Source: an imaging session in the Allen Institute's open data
# Between flashes, VIP cell activity depends on the picture and builds with repetition

A mouse watches the same photograph flash again and again, with half a second of grey between flashes. In its primary visual cortex, the interneurons that make vasoactive intestinal peptide (VIP) become active in those grey gaps. This activity is usually treated as a general signal of expectation or surprise that says nothing about what was shown.

In the session described here it says a good deal. The gap activity of all 23 recorded VIP cells depended on which picture was being repeated. The pattern took some six flashes to form, after which a single gap identified the picture, out of eight, about half the time. When the picture changed, the cells' activity fell by half on average and began to rebuild, even if the mouse ignored the change. These cells seem to reflect which picture is repeating, and for how long.

## The circuit and the experiment

VIP cells are inhibitory neurons that mainly inhibit other inhibitory neurons, above all those that make somatostatin (SST). Since SST cells restrain the excitatory pyramidal cells, VIP activity can raise the gain of the cortex. SST cells inhibit VIP cells in return. The two have opposite tastes: strong, high-contrast stimuli favour SST cells and tend to suppress VIP cells (Millman et al., 2020, eLife). Running activates VIP cells (Pakan et al., 2016, eLife). Experience matters too. Novel pictures drive them, whereas familiar pictures suppress them and leave them ramping up between flashes (Garrett et al., 2020, eLife).

The cells here lay 175 µm deep, in layer 2/3, in a six-month-old female mouse. They expressed the calcium indicator GCaMP6f and were imaged 31 times a second. Activity is given as the percentage rise in fluorescence over baseline (ΔF/F), and differences as percentage points; a bright background makes both underestimates. Light leaking from the screen confirmed the stimulus timing to within one imaging frame, and was subtracted along with the glow of the surrounding tissue.

For an hour, a picture appeared for 250 ms every 750 ms, and the mouse earned water by licking when the picture changed. A series of one picture typically lasted 14 flashes. On 166 occasions a flash was left out. Five minutes of grey screen came before and after the task, and ten showings of a 30-second film ended the session. The mouse had trained on different pictures, and this was its fourth session with these eight, so they were neither new nor long familiar.

The mouse ran for 85% of the task and stopped to lick. During about 45 minutes of active work it caught 67% of changes. It also guessed often, licking at 27% of the repeats that came when a change was possible, including about half of 20 sham changes, scheduled like real ones but with the picture unchanged. In two other stretches, ten minutes in all, it ran steadily and let all 61 changes pass. Those stretches help to separate seeing from acting.

## 1. The cells shift from a novel to a familiar pattern in about ten minutes

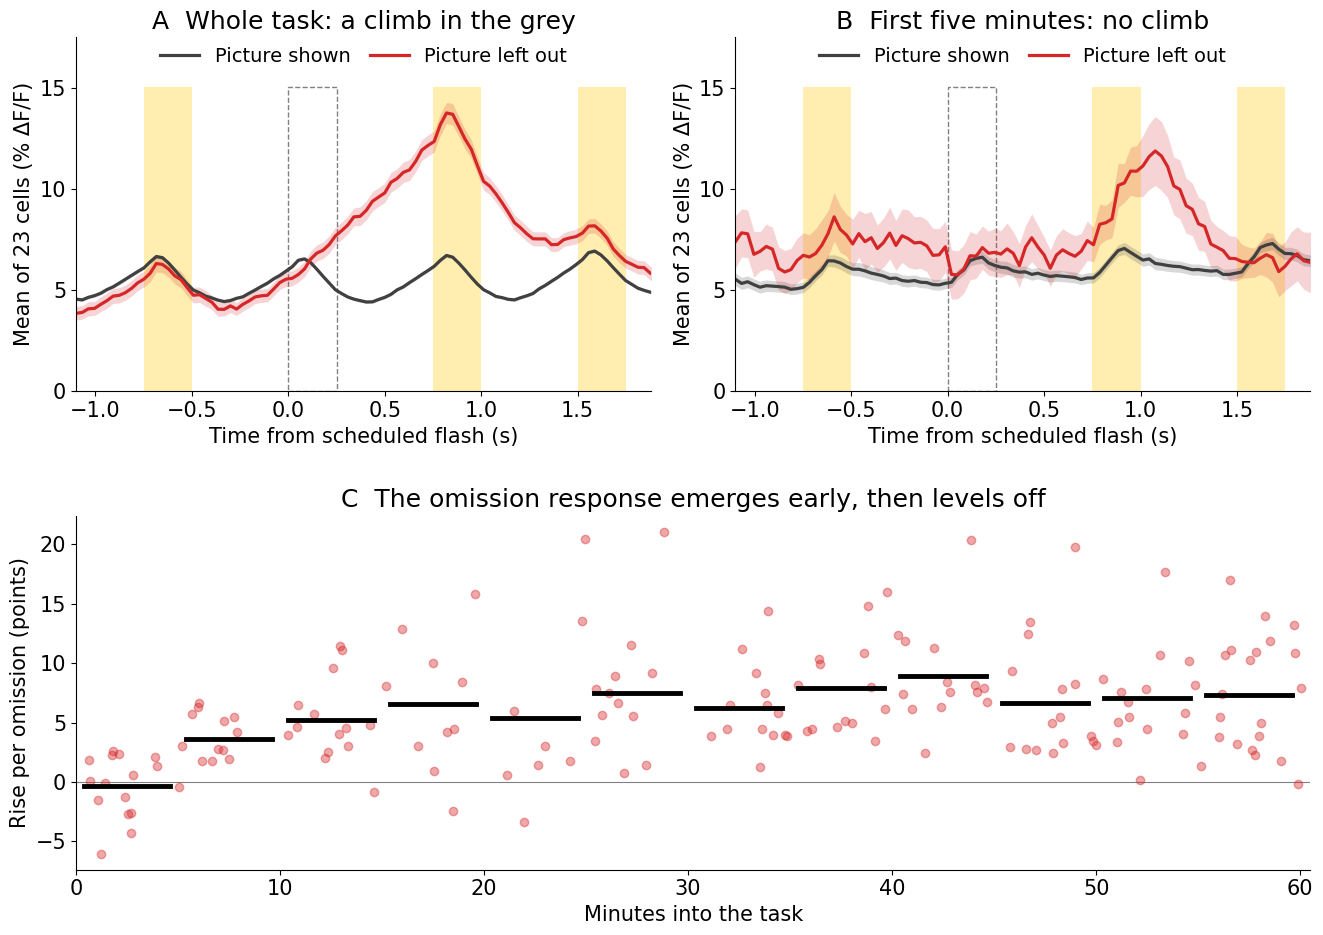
*Yellow bars mark pictures, and the dashed outline marks the flash that was shown or left out. Bands are standard errors. In C, each dot is one omission and black bars are five-minute means.*

Over the whole task, 16 of the 23 cells climbed during an ordinary gap. The population peaked less than 100 ms after the next picture appeared and then fell. When the picture was left out, 19 cells rose further, taking the population from 4.4% to 10.5% and on to a peak of 13.5% just after the pictures resumed. Running speed did not change during the omission. This is the known pattern for familiar pictures.

The climb steepened a little around the time the missing picture was due, then held at 8 to 10 points per second with no distinct burst. The simplest mechanism is that each picture inhibits the cells, and they escape for as long as the screen stays blank. Spike recordings from visual cortex in the same task likewise show uninterrupted ramps through omissions (Nitzan and Buzsáki, 2025, Science Advances).

Unexpectedly, the session did not start this way. For the first five minutes the population behaved as if the pictures were novel: it rose by about 1 point at each flash and sank in the gap. The 15 omissions in that time produced no rise (−0.4 points) until the picture returned. The omission response reached 3.6 points in the next five minutes and averaged 7.0 thereafter, with no reliable further growth. It was larger after the first ten minutes in 21 cells, and running, pupil size and the mix of pictures did not explain the difference. The inhibition evoked by half-familiar pictures may need some minutes to take hold, although one session cannot separate this from the mouse settling into the task.

## 2. Activity in the gap depends on the picture

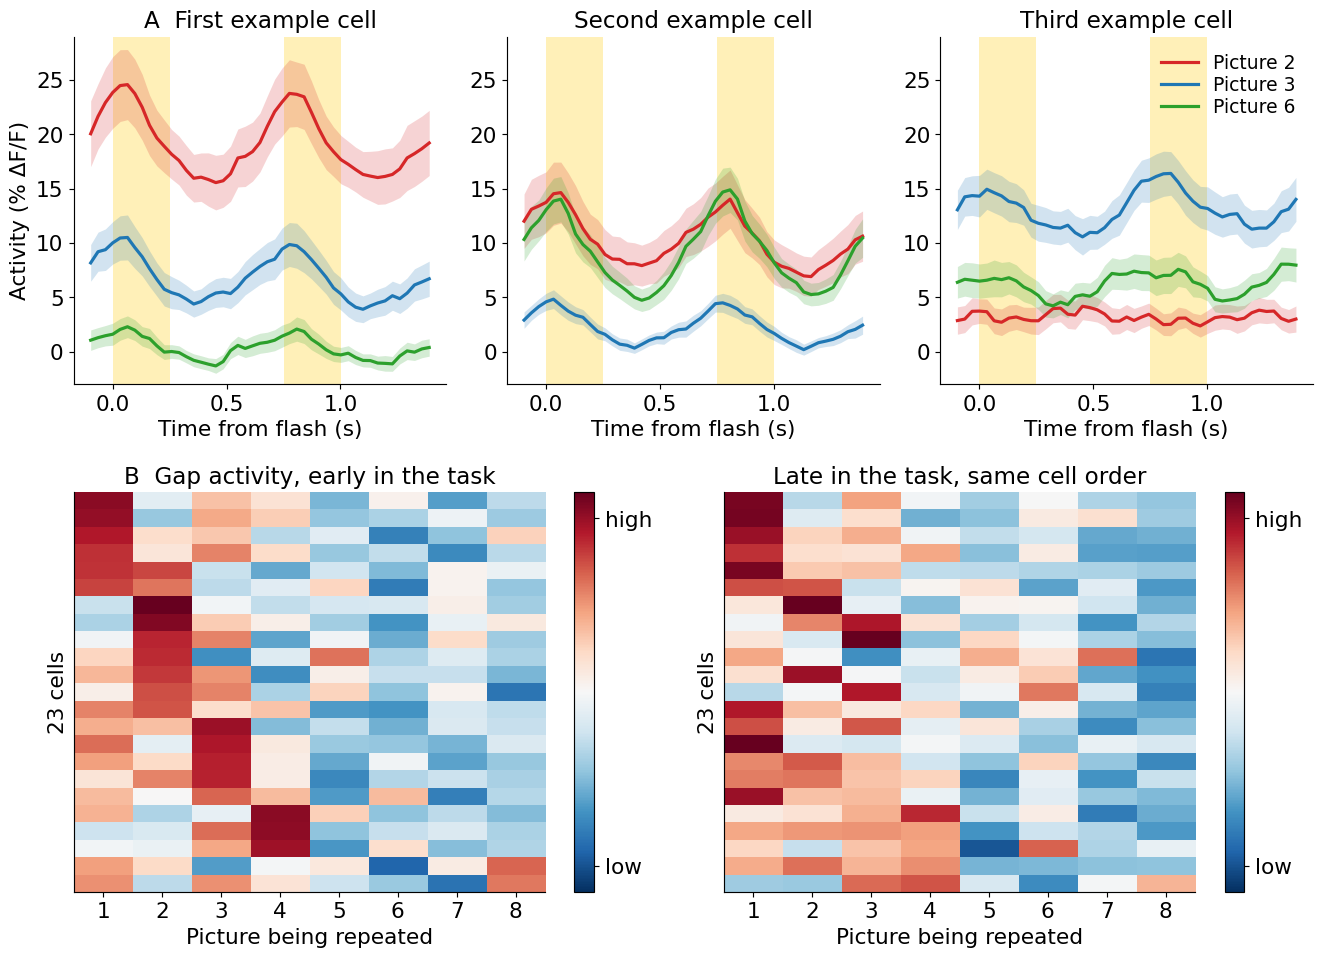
*A shows three of the clearest cells, from the fifth flash of a series onward. B shows every cell, each scaled to its own range. Pictures are numbered from most to least effective for the population.*

In the last 300 ms of the gap the screen is always the same grey. Yet over flashes five to ten, mean activity there ranged from 1.4% for the least effective picture to 6.3% for the most effective. Every cell distinguished the pictures better than shuffled series did. In the median cell, picture identity explained 18% of the variation from one series to the next, against 3% by chance, and in the best cell it explained 47%.

The cells shared a broad ranking, with 18 of the 23 favouring one of three pictures, but they differed in detail. One cell sat near 18% for a particular picture and at zero for another. A second cell was strongly active for both, and nearly silent for a third. These differences carried most of the information. From the fifth flash onward, the pattern across cells in one gap identified the picture 49% of the time in held-out stretches of the session, about as well as during the flash itself. Chance is 12.5%, and the population's average level alone gave 15%.

The mouse's behaviour does not explain this. Running, licking, pupil size, gaze and brain movement together identified the picture about 20% of the time, largely through the pupil, and removing their influence barely changed the cells' score. Nor is it all calcium left over from the preceding flash. The signal faded with a time constant of about 0.6 seconds, and with that remnant removed a gap still identified the picture 33% of the time. Two of the three most effective pictures were followed by the steepest climbs, which a fading signal cannot produce. The third was followed by almost no climb.

The information survived into omissions, when the picture could be identified 33% of the time after about a second of blank screen, partly from lingering calcium. This seems to conflict with a report that, for familiar pictures, VIP omission responses carry no information about the preceding picture (Najafi et al., 2025, iScience). But the information here lay mostly in the slow, standing level of activity. The extra rise during an omission gave only 21%, and was selective in just one cell. Sharp calcium events in ordinary gaps gave 15%, hardly above chance. A largely unselective omission response can therefore ride on a selective background.

A likely source of that background is the local network. Each picture engages a different set of pyramidal and SST cells, and each VIP cell would inherit the balance of excitation and inhibition among its own inputs.

## 3. A new picture lowers activity, and repetition slowly rebuilds it

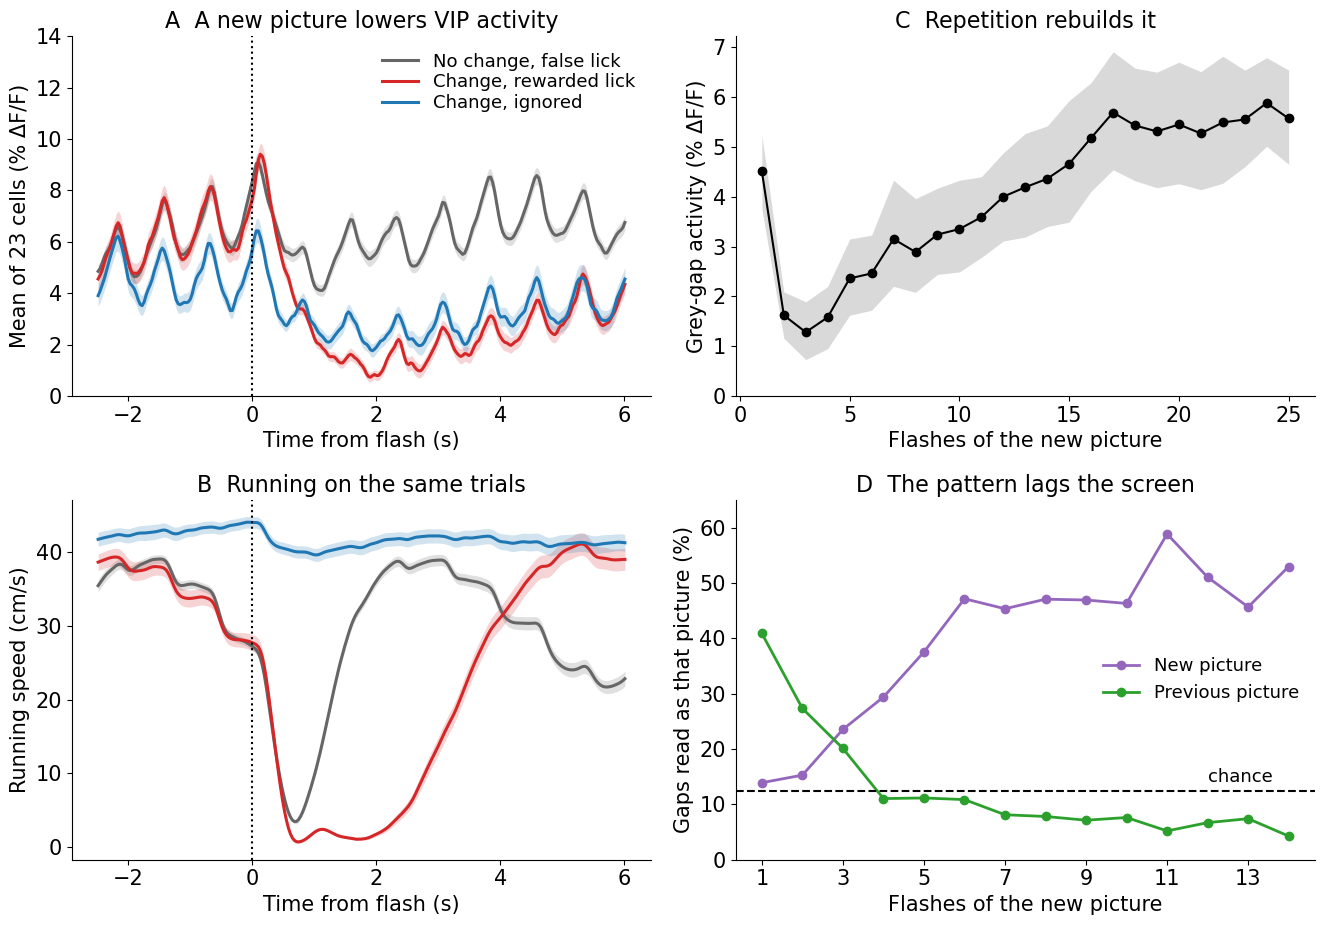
*A and B compare false licks, rewarded changes and changes ignored during steady running, with standard errors. C follows the 55 series that lasted at least 25 flashes, with a 95% interval. D shows which picture the gap pattern points to, lingering calcium included.*

Across 230 changes, mean activity fell from 5.8% just beforehand to 2.7% between 1.5 and 3 seconds afterwards. Twenty cells fell reliably. Across all 34 sham changes, activity barely moved (4.6% to 4.2%).

The obvious suspect is that the mouse stops running to drink. Two comparisons show that stopping is not the whole cause. On 68 changes the mouse neither licked nor stopped, staying near 40 cm/s, and activity still fell from 4.5% to 2.4%. On 238 false licks it braked almost to a halt while the picture stayed the same, and activity dipped only briefly, standing at 6.0% in the same later window against 6.7% before. Behaviour probably does add to the fall, which was deepest after rewarded changes (6.6% to 1.4%), when the mouse stood still for longest.

Recovery was slow. In long series, gap activity was 1.5% on flashes two to four, 3.2% on flashes eight to ten, and levelled off at about 5.5% some 13 seconds after the change. Roughly half of the early recovery went with behaviour. In series with steady running and no licks, the gain by flashes eight to ten was 0.9 points, against 1.7 overall. Even in those series the climb within each gap nearly tripled, so the recovery is more than calcium piling up. The fall was not universal: changes to the two most effective pictures produced little or none.

The pattern across cells also took time to form. It pointed to the new picture only 14% of the time in the first gap after a change, and 47% by the sixth. That first gap pointed to the old picture 41% of the time, but this need not be a memory: with leftover calcium removed, the figure fell to 17%, close to chance. The new pattern still formed gradually with that calcium removed, and also when the mouse neither licked nor stopped.

Adaptation offers a mechanism. During a sustained grating, most SST cells weaken over seconds while VIP cells strengthen (Heintz et al., 2022, Nature Communications). A fresh picture would recruit rested pathways and strong SST inhibition. With repetition those pathways would tire and release the VIP cells, each to a level set by that picture. This is a guess, since no SST cells were recorded.

## 4. Some cells signal the change with a quick burst

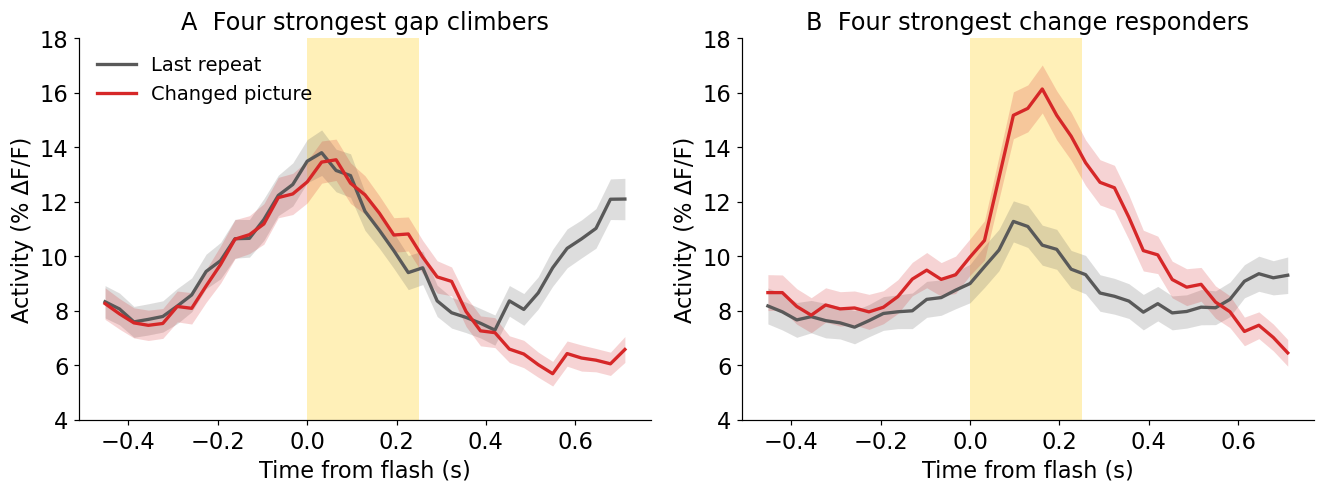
*Two selected groups of cells, around a changed picture and the repeat just before it. The yellow bar marks the picture.*

Before the long fall, nine cells gave a brief extra response to the changed picture. It began about 65 ms after the picture appeared and peaked at about 160 ms, well ahead of the rewarded lick at a median of 580 ms. Across the population it was 1.8 points when the mouse responded and 0.9 when it did not, a difference that was not reliable within active work alone. Its timing suggests direct visual excitation, perhaps through synapses that the previous picture had not tired. Such synaptic fatigue has been proposed as the memory that supports this task (Hu et al., 2021, PLoS Computational Biology).

The strongest bursters were not the strongest climbers. The four best climbers rose 4.1 points in an ordinary gap but added only 0.8 at a change. The four best bursters rose 0.7 in the gap and added 3.7 at a change. The climbers registered the change later and with the opposite sign, by failing to climb in the next gap.

Across all 23 cells the two properties were unrelated, and several cells did both, so they look like independent traits rather than two cell types. Still, a picture-driven response, typical of novel pictures, coexisted with the familiar ramp in one small patch of cortex. The burst shrank from 2.1 to 0.8 points over the hour, though that decline too was not reliable within active work alone.

## 5. Preferences largely persist through the hour

A cell's profile across the eight pictures was similar early and late in the task, with a median correlation of 0.72. Comparing one cell's early profile with another cell's late profile gave 0.39, so the stable part is individual as well as shared.

There were modest signs of drift. Random halves of the session agreed somewhat better, at 0.82. The pattern from the first 20 minutes identified pictures in the last 20 at 33%, against 44% between random thirds of the session. Without the opening ten minutes, however, early and late profiles agreed about as well as random halves (0.80 against 0.81), and cells changed their favourite picture no more often than sampling noise predicts. Fixed connections, with a gain that varies with the animal's state, would give this result. So would modest plasticity early in the session.

## 6. The cells say little about the next lick

If VIP activity readied the cortex for detection, it should be higher before successful trials. During active work it was not. Just before a change it averaged 6.4% when the mouse went on to respond and 6.3% when it missed. Half of those misses were merely late licks, but the true misses showed no deficit either.

Activity was a little higher before flashes that drew a false lick, 6.8% against 5.7%. By then, however, the mouse was already slowing, to 28 cm/s against 39. With running, picture and elapsed time taken into account, the difference shrank to half a point or less and was no longer reliable.

Nor were the cells a speedometer. During the task they were less active at rest than in motion (3.0% against 5.3%), but their moment-to-moment correlation with speed was 0.01. When the mouse gave up working, it ran faster and had a slightly wider pupil, yet gap activity at a similar point in a series was lower (2.8% against 3.6%). Engagement may add a drive of its own.

Reward brought no general activation, although it recruits VIP cells across the cortex in mice learning an auditory task (Szadai et al., 2022, eLife). Twenty cells were less active after water arrived. Here water always followed a picture change and came with a halt, and their suppression could have hidden a reward signal.

## 7. No cell was indifferent, and switches of scene moved them strongly

No cell failed every test. Of the four without an omission response, one was among the strongest bursters. Another was the only cell whose activity rose, slightly, after reward. All four distinguished the pictures. Truly silent VIP cells may have been missed, because inactive cells are hard to see with this indicator.

When the flashes began, mean activity over half a minute dropped by about 3 points, though the mouse also stopped to lick. When they ended, it jumped from 6.6% to 18.2%, although the mouse was running more slowly. Both fit inhibition by pictures. The first showing of the film does not. It raised activity to 20.4%, from 10.9% on the preceding grey screen. The second showing gave 7.4%, and the remaining eight averaged 3.8%. Twenty-two cells were most active on the first showing, with running speed and pupil size much the same throughout. Twenty cells followed the film's time course reliably on later showings, though running also varied with the film.

Repetition thus strengthened VIP activity for a flashed picture and weakened it for a film. Each switch happened only once, so this is a weak basis for theory. One guess is that the film's arrival supplied a separate excitation, perhaps from neuromodulators or higher areas, that overrode visual suppression and faded within a minute.

## What this suggests about the circuit

In this one mouse, VIP cells worked on several time scales. Some burst within a tenth of a second of a new picture. Most climbed over the half second of each gap, a response that emerged during the first ten minutes. Over 4 to 13 seconds they settled into a pattern and a level particular to the picture being repeated.

That pattern is too slow to tell the mouse that a change has happened, and nothing here shows that the animal uses it. If VIP cells disinhibit their neighbours as they do in other experiments, the pattern could instead restore gain to a network worn down by repetition, just before the next picture arrives. Recording SST and VIP cells together would test the proposed mechanism: the pictures that leave a VIP cell quietest should be those that most strongly drive the SST cells that inhibit it.

